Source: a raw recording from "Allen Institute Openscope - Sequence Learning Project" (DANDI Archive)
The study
Head-fixed mice on a running wheel passively watch three 2 s greyscale natural clips (A, B, C) while four visual cortical areas are imaged at two depths each. It asks whether cortical neurons come to predict a learned sequence, and whether this is common to several areas.

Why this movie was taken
It is one recording of many, not chosen for what it shows. Awake female mouse 686385, 167 days, Cux2-CreERT2;Camk2a-tTA;Ai93(GCaMP6f), 50 min into a training session (three earlier on record), in the random-order block after 500 A-B-C repeats. Two-photon, primary visual cortex, 275 µm deep; GCaMP6f in upper-layer excitatory neurons brightens when a cell fires. Left: fluorescence. Right: same field, dF/F against each pixel's median in this clip, 0 (black) to +101% (white); flickering speckle is noise. Pixels 1.17 µm; 0 to 59.26 s, about 0.42 s per frame, each averaging 4 raw frames; motion-corrected, cropped, shrunk, smoothed. Brief events are blurred; steady brightness is removed on the right. Stimuli change every 2 s; from 0.7 s: B C B C A B A B A A A C C grey A C A grey grey B A A B C grey B B A grey C (grey = blank screen). Running speed about 0, within 1 cm/s.

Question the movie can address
Which cells change brightness, when, and does this relate to the stimuli?

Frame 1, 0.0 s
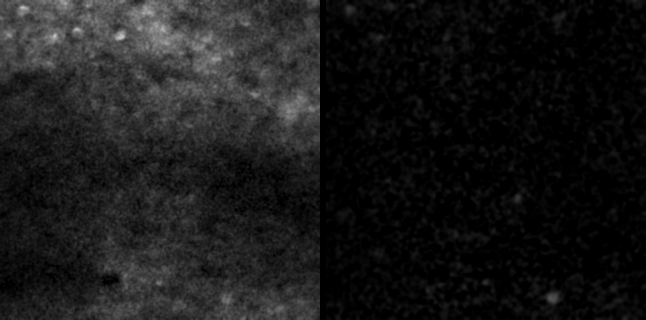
Excitatory neurons of upper-layer primary visual cortex are being filmed here, at a depth near the layer 2/3 to layer 4 border. They receive thalamic and local cortical input, and inhibitory interneurons, unlabelled here, help keep their firing sparse. When a cell spikes, calcium enters through voltage-gated channels and binds GCaMP6f, which brightens within tens to hundreds of milliseconds and fades over several hundred more, so each 0.42 s frame reports summed recent firing rather than single spikes. In mice of this genotype imaged over a similarly large field, most one- and two-spike events go undetected [PMC8060029], so a dark cell is not necessarily silent. The random-order block separates a cell's preference for a clip from its dependence on what came before, although one minute gives few repeats of each transition.

At this moment the population is mostly quiet. Only one soma-sized spot, in the lower part of the field, stands clearly above its own median, with a weaker one near mid-field and another close to the upper edge; these are probably cells that fired shortly before or during this frame. The mouse is still, so running is not driving them. Clip C has been playing for about 1.3 s, so they could be answering its content, but one moment cannot show this. Broad dim bands in the raw fluorescence are probably shadows of overlying blood vessels, where weak signal would make activity harder to detect. Bright cells there may simply hold more indicator or resting calcium.

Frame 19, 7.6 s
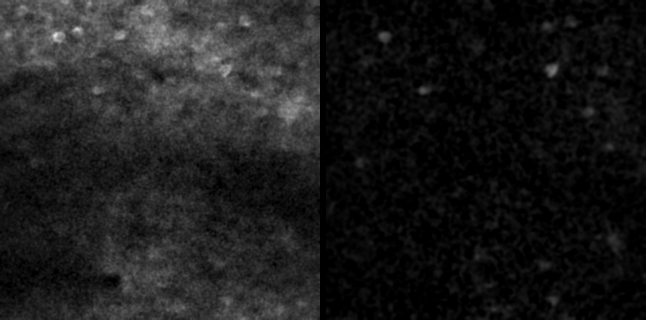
Upper-layer excitatory neurons are firing sparsely, and the active set changes from moment to moment. One neuron near the upper left was already brightening at 0.4 s, before the first B, peaked at 0.8 s and fell back to near baseline by 2.9 s, as expected if a short burst let in calcium that was then cleared; B's onset cannot have started it. Two other cells were briefly active late in that B, fell silent by 2.9 s, then fired again at 3.4-3.8 s, during C. Because they were silent as C began, this was renewed firing, which C could have driven.

The strongest event of the second B came at 5.5 s, 0.8 s in, when an upper-left and a lower-right neuron fired abruptly together. The first was quiet within two frames, while the second stayed active into C, so a shared trigger need not give equal bouts.

Now, about 0.8 s into the second C, several scattered somata are moderately active. Some are bright rings because GCaMP6f is largely excluded from the nucleus. The pair from the first C is silent, so their response does not repeat. Synaptic variability, internal state or different movie content at that instant could explain this. The lower cell bright at the start, also during a C, is weakly active again. Two showings cannot establish clip preference or prediction.

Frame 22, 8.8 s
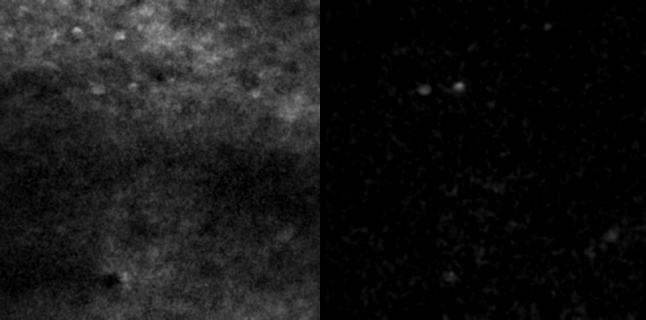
Activity passes from one small group of neurons to another as C ends and A begins, with most cells staying silent. The two strongest cells at 7.6 s, near the upper left and upper right, dim sharply by 8.0 s and are near baseline by 8.8 s. Their firing probably stopped or slowed, letting pumps and buffers clear the calcium. Meanwhile a cell near the bottom edge peaks at 8.0 s and another low in the field at 8.4 s, both still within C. Such staggered responses would fit neurons driven by different moments of a changing clip, but spontaneous firing could look the same.

At 8.8 s two neighbouring somata in the upper-left part of the field stand out. One was active at 7.6 s and then dropped out, so it has probably fired again; the other is newly bright. A starts at about 8.7 s, within roughly the visual delay plus one frame, so I cannot separate an onset response from late C activity.

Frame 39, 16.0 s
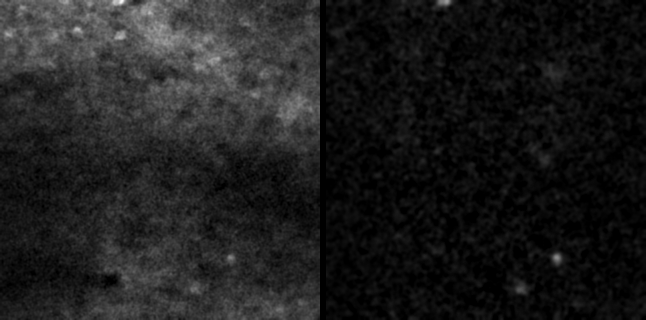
Upper-layer excitatory neurons keep firing in short, staggered bouts, and a few return at similar moments of a clip. The pair lit at 8.8 s is quiet by 10.1 s, late in A, when a neuron in the upper right fires strongly; it is dim at 11.3 s, then weakly active late in B, so its firing is not confined to A. At 10.5 s, about 1.7 s into A, a mid-field cell and a lower one peak strongly together. The mid-field cell is silent through the next B, then fires again at 14.7 s, the last moment of the second A. Recurring input from that part of A would explain this, though two showings could match by chance. A separate upper-left group fires at 13.9 s, midway through the second A, without a counterpart in the first.

The strongest event is a neuron on the upper edge that lights up abruptly 1.0 s into B at 11.8 s and fades by 13.0 s. It returns from 15.6 s, 0.8 s into the next B. The field moves sideways by less than a pixel, so lateral brain motion is unlikely to explain it. Now, about 1.2 s into that B, it is bright with two lower somata, one of which was already strong at 15.6 s. Stronger speckle here makes faint cells uncertain.

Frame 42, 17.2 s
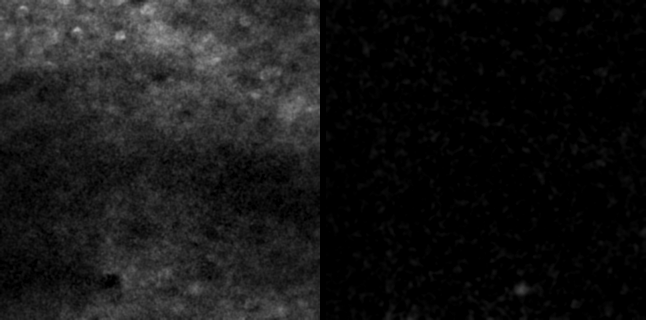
The population quietens as the last part of B gives way to A, with three neurons falling silent at different rates. The strongest lower soma loses most of its signal by 16.4 s, before B ends at about 16.7 s, so the clip change cannot have ended its bout; its firing probably stopped and calcium was cleared. The upper-edge cell fades more slowly and is gone by 17.2 s.

The other lower soma behaves differently: it holds until 16.4 s, nearly disappears at 16.8 s, then returns at 17.2 s, about 0.5 s into A. Renewed firing driven by A would fit, but so would a spontaneous burst or slight movement in depth.

The diffuse background also falls across the field. This could be neuropil, the mixed axons and dendrites around somata, becoming less active as shared input wanes, though a focus shift could do the same. The heavier speckle I noted at 16.0 s may therefore have partly reflected raised background rather than noise alone.

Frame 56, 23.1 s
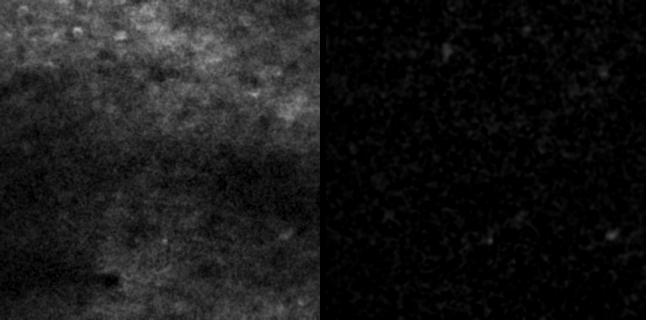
Upper-layer neurons fire at the end of the first two A showings but stay almost silent through the third, so a repeated clip can recall part of a pattern without doing so reliably. The lower soma lit at 17.2 s is silent by 18.1 s. At 18.5 s, 1.7 s into the first A, a neuron near the upper edge, one in the upper right and one mid-left are active; all three return at 20.6 s, 1.8 s into the second A, the mid-left one strongly. The upper-right cell also fired late in A at 10.1 s, if weakly in B too. Content near the end of A probably drives them, yet none responds late in the third A. Synaptic unreliability, adaptation to the repeats or internal state could explain the failure. In other work, V1 cells answer natural movies with precisely timed but stochastic spiking episodes [PMC8397750].

Two lower somata also fire early in the second A and are quiet by 20.2 s, without a counterpart in the first or third.

About 0.2 s into the third A, diffuse signal rises across the field, then falls by 21.4 s. Shared neuropil input at clip onset is possible, but motion in depth remains possible too. Now, about 0.4 s into C, a lower-right neuron is active. The faint upper cell also lit at 21.0 s is active again, so its firing is not A-specific.

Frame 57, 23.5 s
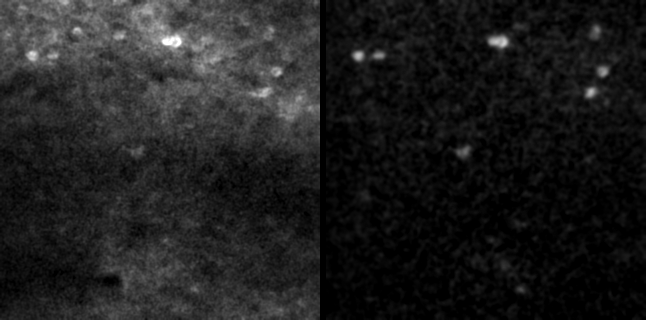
Several upper-layer neurons fire almost together about 0.8 s into C, the most coordinated burst noted so far. Eight somata, mostly in the upper part of the field, brighten within one frame: two touching cells near the top, a pair at the upper left, three at the upper right, and one mid-field. One upper-right cell was already faintly active at 23.1 s. Diffuse signal rises with them to its highest level so far, as shared neuropil input would produce. The lower-right neuron fades meanwhile, and vessel shadows stay in place, so a focus shift is unlikely to explain it all.

Most of the rise comes well after C began, later than the usual first V1 response to a new image, so a particular moment of the clip may drive these cells jointly. The evidence from the earlier Cs is against a fixed response: at 7.6 s, a similar moment of C, different neurons were active, apart from weak signal in one upper-right cell, and at 3.4 s none of these fired. Release from adaptation after three As, surprise at C following A, or shared spontaneous drive could also contribute. The next C, from 24.7 s, offers a test.

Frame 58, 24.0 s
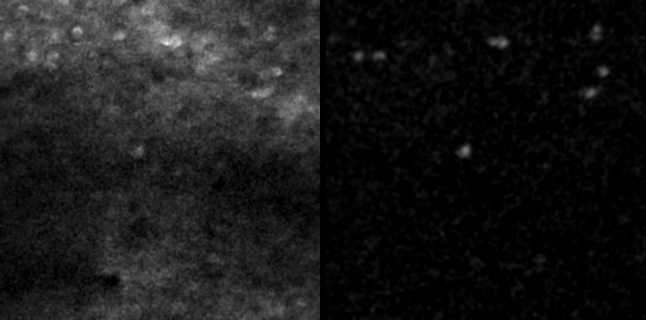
The coordinated burst is ending, and no new group of neurons has clearly taken over 1.3 s into C. The touching cells near the top, the upper-left pair and the two lower cells of the upper-right group all dim together but stay above their own medians. A partial fall within one 0.42 s frame fits firing that has stopped or slowed sharply, with the remaining signal mostly calcium still being cleared and GCaMP6f releasing it. Their shared rise and fall suggests a brief common drive, though it cannot separate clip content from internally generated input.

Two cells differ: the mid-field soma and the one nearest the upper-right edge keep most of their signal. They probably fired later or longer than the others, so the group is not perfectly synchronous. Diffuse background and the faint lower spots also weaken, perhaps because neuropil input is waning, though slight movement in depth could contribute.

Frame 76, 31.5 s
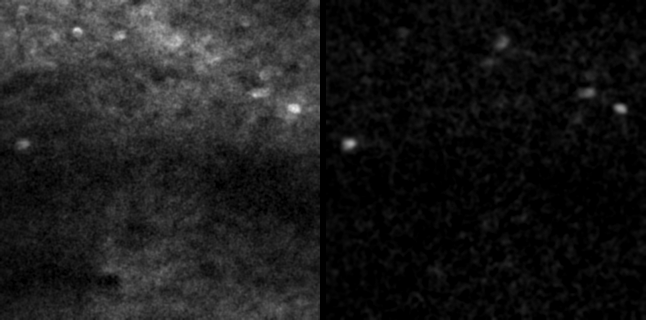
Part of the earlier C burst returns 0.8 s into this C, giving limited support to shared drive from that moment of the clip. One of the touching cells near the top and one upper-right cell are active again, while the upper-left pair and the mid-field neuron are not; cells at the left and far right are strongly active instead. The C from 24.7 s was a fair test and failed: 0.8-0.9 s in, only one of the eight burst cells, near the upper-right edge, was active, and it had begun earlier. The two Cs that recruited the returning cells both followed A, whereas that one followed C, so clip content and the preceding clip cannot be separated. Variable synaptic input, internal state or chance could also explain the mismatch.

Firing does not require a clip. A neuron in the lower-right corner, faint at 26.9 s, peaks strongly at 27.3 s, about 0.5 s into grey, with several weak cells near the top; three others are active late in grey. Lingering visual input, a response to clip offset or spontaneous drive could cause this. Another bottom neuron is strong 0.3 s into A but dims by late A. At 30.7 s, late in A, the upper-right and mid-field neurons that fired late in A at 10.1-10.5 s are active again, which strengthens the case that this part of A drives them.

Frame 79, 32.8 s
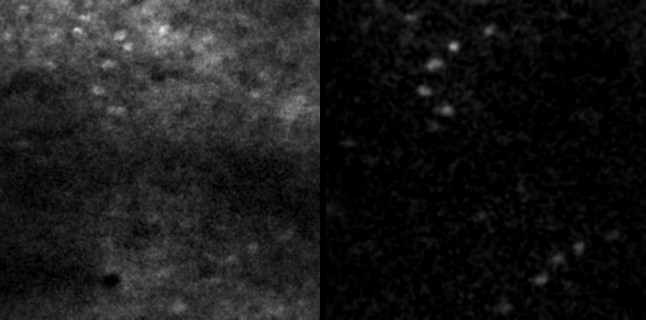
Activity passes from one set of upper-layer neurons to another while C is still playing. The far-right neuron and the upper-right cells active at 31.5 s hold through 31.9 s, then fall almost to baseline by 32.4 s. The far-left cell fades more gradually, probably through a tapering or later burst. Meanwhile a cluster at the upper left is recruited in steps: three cells appear at 31.9 s, two of them for that frame only; about four others join at 32.4 s, and at least one more by 32.8 s, when the strongest of the 32.4 s group has gone quiet. The third cell from 31.9 s and at least two from 32.4 s persist. Changing clip content reaching neurons with different receptive fields could explain this, as could local recurrent excitation or spontaneous activity.

Three lower-right somata also become active together by 32.8 s, while a bottom-edge cell that peaked at 32.4 s weakens. One of the three is the lower soma that was strong midway through B at 15.6-16.0 s, so its firing is not confined to B. A begins at about 32.7 s, so this frame probably still reflects mostly late C, and I cannot assign the lower-right group to A's onset.

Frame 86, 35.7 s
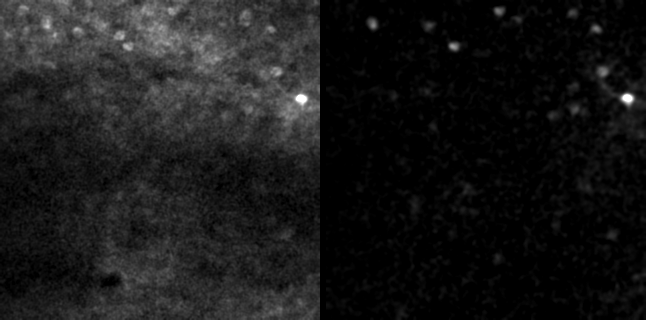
The population falls nearly silent early in A, then fires again from mid-clip and carries on into grey. The upper-left cluster and lower-right somata fade by 33.2 s, and the lower-right group is gone by 33.6 s, so A's onset did not sustain them. Diffuse signal drops too, perhaps because neuropil input wanes or inhibition rises, though slight movement in depth could contribute.

Renewed firing begins at 34.0 s, 1.3 s into A, when one cluster cell fires more strongly than in C and others join. By 34.5 s about a dozen somata are active, before grey starts at about 34.7 s, so the blank cannot have recruited them. They include the mid-left neuron that fired at the end of two earlier As, further support for drive by late A. These cells then mostly dim, but others take their place and the number active stays roughly level: a right-side neuron peaks at 34.9 s, and an upper-left one stays active.

At 35.7 s, 1 s into grey, a far-right neuron fires very strongly after only a faint signal at 35.3 s. A thin process beside it, probably a dendrite, lights up too. This is late for a simple offset response, so recurrent or spontaneous drive is plausible. One cell near the top, active in late C, fires again, so it is not clip-specific.

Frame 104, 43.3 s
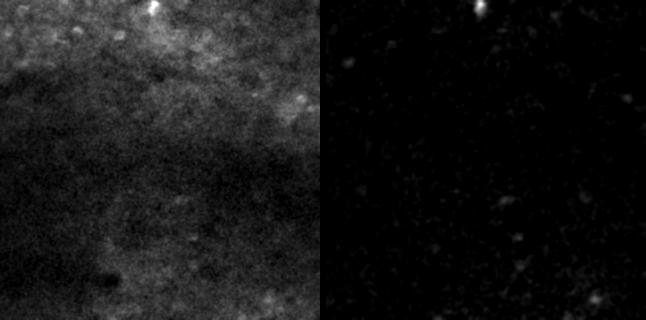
Upper-layer neurons fire strongly during the long blank, then fall almost silent in the first A after it. The far-right neuron weakens by 37.0 s, then fires a second strong bout at 37.4-37.8 s and is already fading by 38.2 s. Others follow in turn: the bottom-edge neuron begins at 37.4 s, a mid-left one at 37.8 s, and one in the upper-left corner peaks at 38.2-38.7 s, so they overlap without being synchronous. This is 2.7-4 s after the last clip ended, too late for a simple offset response, and strengthens the case for recurrent or internal-state drive.

At 39.5 s, 0.8 s into B, most have faded and a close lower-right pair is active; one member strengthens at 39.9 s as the other fades. That cell was also strong about 0.8-1.2 s into B at 15.6-16.0 s, and its partner fired 1.0-1.4 s into B at 11.8-12.2 s, so mid-B content probably drives both, unreliably. The bottom-edge neuron dims, recovers at 39.9 s and fades after 40.8 s, so it fires again rather than only clearing calcium.

Activity is minimal until 1.3 s into A. A far-left neuron and the far-right one then fire at 42.4-42.9 s, and a top-edge neuron builds from 42.4 s, before the second A at about 42.7 s. At 43.3 s it is strong and lower-right somata are weak, so this A did not start its bout.

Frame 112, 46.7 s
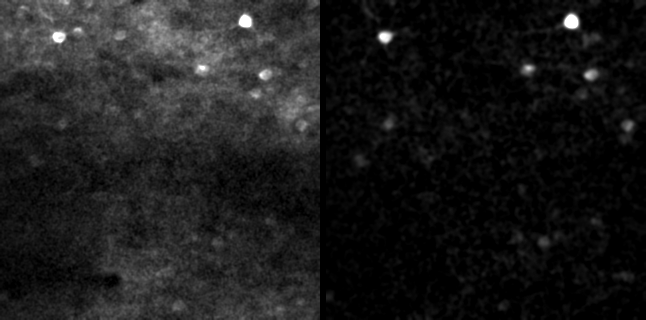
One upper-right neuron fires strongly across two clips, then several other upper-layer neurons join abruptly as B gives way to C. The upper-right cell lights up 1 s into A, weakens by 44.6 s, then brightens again and stays bright throughout B. That outlasts a single brief GCaMP6f transient, so it probably fires repeatedly. At 45.4 s thin processes beside its soma light up too, probably dendrites filled with calcium by back-propagating spikes or local input. Meanwhile the top-edge neuron fades. Two neighbouring mid-left somata brighten at 44.1-44.6 s, at or just before B's onset, stay moderately active until 46.2 s, perhaps through shared input, then go quiet; B probably did not start their firing.

Now a strong upper-left cell, two upper-right neurons and one at the far right are newly active, with weaker ones elsewhere. C starts at about 46.7 s, so late B content or spontaneous drive is likelier than C's onset to explain this, allowing for visual delay. B to C is a trained transition, but one event cannot show anticipation.

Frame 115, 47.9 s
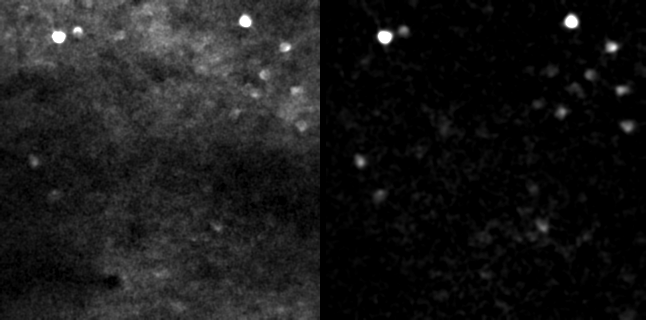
Upper-layer neurons fire in two overlapping phases as C gets under way. By 47.1 s the upper-left, far-right and two upper-right neurons have all weakened, so the burst at B's end was already subsiding. A second phase builds by 47.5 s, 0.8 s into C: the upper-left neuron brightens further, its neighbour joins, and the far-right neuron recovers. A process running from the upper-left soma lights up too, probably a dendrite carrying back-propagating spikes. The neighbour is dimmer by 47.9 s, while three other upper-right neurons, recruited in steps, are strongest now. A mid-left neuron also builds, and the persistent upper-right neuron stays near the display limit, hiding changes in its rate.

The timing within C resembles the burst at 23.5 s, but the cells differ: this upper-left pair is not that pair, and none of the eight burst neurons is active 0.8 s into this C. A fixed response to that moment of C therefore cannot explain both events. This C follows B, the trained order, whereas the two Cs that shared cells, at 23.5 and 31.5 s, followed A; context, unreliable input or internal state could each account for the change.

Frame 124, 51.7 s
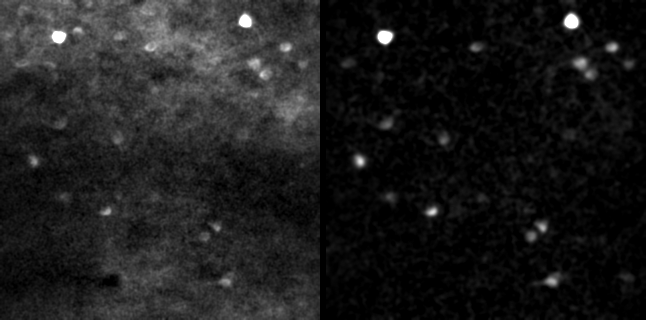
Two upper-layer neurons, at the upper left and upper right, stay highly active from C through grey into B, while most other cells take turns around them. They wax and wane together: both weaken toward C's end, rise at 49.6 s, 0.9 s into grey, weaken by 50.4 s, and surge at 51.3 s, 0.6 s into B, when thin processes radiating from both somata, probably dendrites, fill with calcium. These renewed rises argue for repeated firing rather than slow clearance alone, and clip content cannot be the only drive. Shared input to the two is plausible.

Most of the other right-side neurons recruited during C fade around the switch to grey, but one in the upper right persists, is already recovering at 49.2 s and stays strong into B. At 49.6 s mid-left neurons re-brighten and a bottom-right one briefly fires, perhaps through recurrent drive. Two more right-side cells appear at 50.9 s, too close to B's onset to assign to it.

B brings broader recruitment: a close lower-right pair is active at 51.3 s, followed at 51.7 s by cells across the field. This is not the pair seen 0.8 s into B at 39.5 s, which stays silent, so different neurons can answer the same clip at a similar moment. One member was also moderately active in C.

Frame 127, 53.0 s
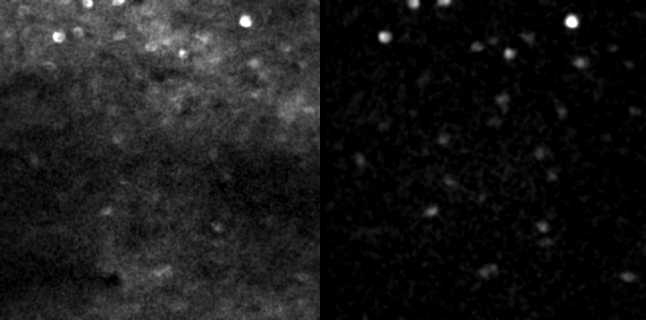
Upper-layer neurons hand over activity in steps through the second half of B, and the long firing of the two dominant cells begins to ease as B repeats at about 52.7 s. The upper-left cell stays very bright to 52.5 s, then falls sharply by 53.0 s, so its firing has probably slowed or stopped. The upper-right one remains strong.

Among cells recruited earlier in B, the bottom neuron is gone by 52.5 s and the mid-left one fades gradually. Only one member of the lower-right pair strengthens at 52.1 s before dimming, so shared input does not keep the two locked together. A neuron near the top, one right of mid-field and a low elongated signal, perhaps touching cells, appear by 52.5 s, so the second B cannot have recruited them.

At 53.0 s, a second top-edge cell joins one that appeared at 52.5 s, and a lower-left neuron re-brightens. The second B's onset or late input from the first could explain these changes, though motion at the edge remains possible.

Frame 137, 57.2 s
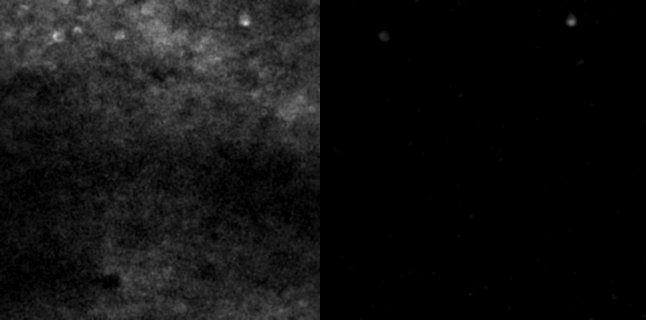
Upper-layer neurons thin out through the second B, regroup briefly around the switch to A, then fall almost silent by 0.5 s into grey. The second top-edge cell that appeared at 53.0 s stays strong through 53.8 s before fading. At 53.8 s the upper-left cell surges again, so its drop at 53.0 s was a pause, not the end of its bout. The upper-right cell weakens then, but surges at 55.1 s, when faint processes beside it, probably dendrites, light up, and dims at 56.3 s as the upper-left one rebounds. Having surged together at 51.3 s, they now peak at different times, so one common drive cannot explain both.

Diffuse signal rises at 54.6 s with weak mid-field and bottom somata, and holds at 55.1 s; all are largely gone by 55.9 s. Since the rise is already there as A begins at about 54.7 s, late B or internal drive is at least as likely as A's onset.

Diffuse signal falls sharply by 56.3 s, before grey, so the blank cannot have started the decline. By 57.2 s the whole field is about 6% below its median, evenly and within vessel shadows too. Waning neuropil input or an internal-state change is plausible, though a focus or illumination shift would look similar. Both dominant cells retain only weak signal, probably mostly calcium still being cleared.

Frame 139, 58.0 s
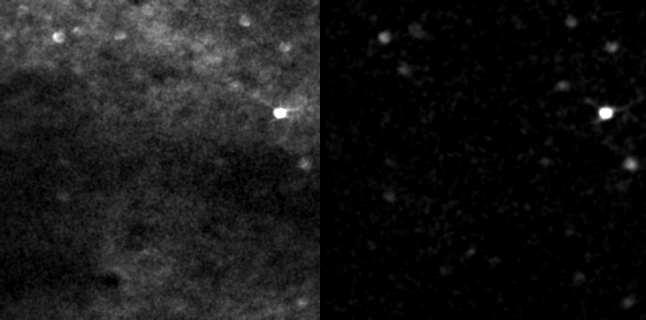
Upper-layer neurons become active again during the blank, led by one abrupt, intense burst. At 58.0 s, 1.3 s into grey, a right-side neuron saturates the display after no clear signal at 57.6 s, and its thin processes light up too, probably dendrites filled with calcium by back-propagating spikes. Neighbouring cells stay in place, so movement in depth is unlikely to explain so large a rise. The far-right neuron that fired strongly 1 s into an earlier grey, at 35.7 s, is a different cell and stays quiet now, so similar delays in two blanks do not mean that the same cell responds.

Other cells build gradually: a far-right and an upper-right neuron are faint at 57.6 s and stronger now. The upper-left cell also climbs from 57.2 s, so it was probably starting to fire again rather than only clearing calcium, as I suggested. The upper-right dominant cell keeps fading. Diffuse signal partly recovers from 57.6 s. With C not due until 58.7 s, recurrent drive, a delayed effect of A's end or a change in internal state could explain this.

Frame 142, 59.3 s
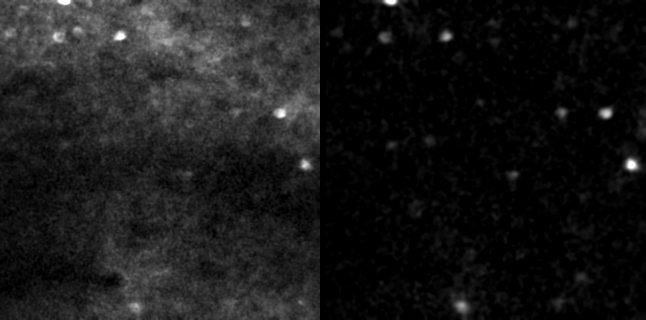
Upper-layer neurons move from blank-period firing into a new set of active cells as C begins at about 58.7 s. A neuron near the top fires strongly by 58.4 s, still in grey, and thin processes on both sides of its soma, probably dendrites, light up with it. It peaks at 58.8 s, but C cannot have started its bout; this cell was also active late in two As, at 18.5 and 20.6 s, so it needs neither clip. The right-side neuron stays saturated to 58.4 s, then declines over the next two frames, as expected if firing slowed and calcium was cleared. The far-right one stays bright into C, so it probably keeps firing.

At 59.3 s, 0.6 s into C, a top-edge neuron saturates abruptly and a bottom one joins, late enough for a visual response. It is not the top-edge cell active 0.6 s into A at 43.3 s, so it gives no evidence for a general response to clip onsets; spontaneous firing remains possible. The upper-left cell nearly vanishes, then weakly returns, so its renewed firing was brief. One showing cannot establish C preference or prediction.

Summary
Upper-layer excitatory neurons in primary visual cortex fire sparsely. Visual and recurrent input drives them, inhibition (unlabelled here) probably limits them, and GCaMP6f reports the calcium that spikes let in. With the mouse still, the population moved between quiet and brief, staggered bouts, with mostly different cells active each time. Few cells were active at 0.0 s. Eight somata brightened almost together at 23.5 s, 0.8 s into C, and dimmed by 24.0 s. An upper-left cluster was recruited in steps over 31.9-32.8 s, late in C, then faded as A began. Strong firing also occurred during blanks (27.3, 35.7, 37.4-38.7 and 58.0 s). From 43.7 to about 57 s, an upper-right neuron fired in repeated bouts, joined by an upper-left one from 46.7 s; both surged at 51.3 s, early in B, while many other cells joined briefly. After near silence at 57.2 s, other neurons fired in grey and into C by 59.3 s. Dendrite-like processes lit up with the strongest somata.

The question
The movie answers partly. Which cells brighten, and when, is clear to about 0.4 s. A link to the stimuli is present but weak and unreliable: across about 150 active cells, activity patterns are more alike between showings of the same clip than when clip labels are shuffled (fewer than 1 in 1000 shuffles match it), most clearly for A. Candidates are a mid-field cell late in A (10.5, 14.7, 30.7 s), a mid-left cell late in A (18.5, 20.6, 34.5 s), a lower-right cell midway through B (15.6, 39.9 s, once also at 32.8 s) and an upper-edge cell in mid to late B (11.8, 16.0, 52.5 s). Each stayed silent in most showings of its clip, in line with precisely timed but stochastic episodes in V1 [PMC8397750]. Two cells of the 23.5 s burst returned 0.8 s into C at 31.5 s, and not in Cs that followed B or C; both recruiting Cs followed A, so preceding clip and chance cannot be separated. The burst at 47.5 s used other cells. Firing that began before a clip change (0.4, 46.7, 58.4 s) or in grey shows that clip onset cannot explain everything. Prediction cannot be judged: one minute holds few repeats of each transition, and there is no pre-training or sequence-block comparison.

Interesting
1. Two neurons fired in long, repeated bouts across C, grey and B (about 46.7-56 s; bright at 51.7 s), surging together at 49.6 and 51.3 s but peaking apart by 55.1-56.3 s. They stayed strongly lit for about 14 and 10 s, against 3.4 s or less in every other cell. This could mean persistent recurrent drive, high excitability or abnormally high indicator expression. I am confident of the duration, not the cause. Test: follow them across the session and make targeted recordings of spikes.

2. Some of the strongest firing came 1-3.5 s into blanks, in different cells each time. It could be spontaneous, a delayed offset response or a trace of the expected clip; after sequence training, other work found raised V1 activity when an expected stimulus was omitted [PMC10849505]. I am confident it occurred, unsure why. Test: average many blanks sorted by preceding clip, with pupil size and longer grey periods.

3. Nearby upper-left somata, and separately a lower-right group, were active together at 32.8 s. This could reflect shared retinotopic input or local connections. I am moderately sure of the grouping in this one event; chance remains possible. Test: map receptive fields, compare pairwise correlations with distance against shuffled data, and photostimulate single members.

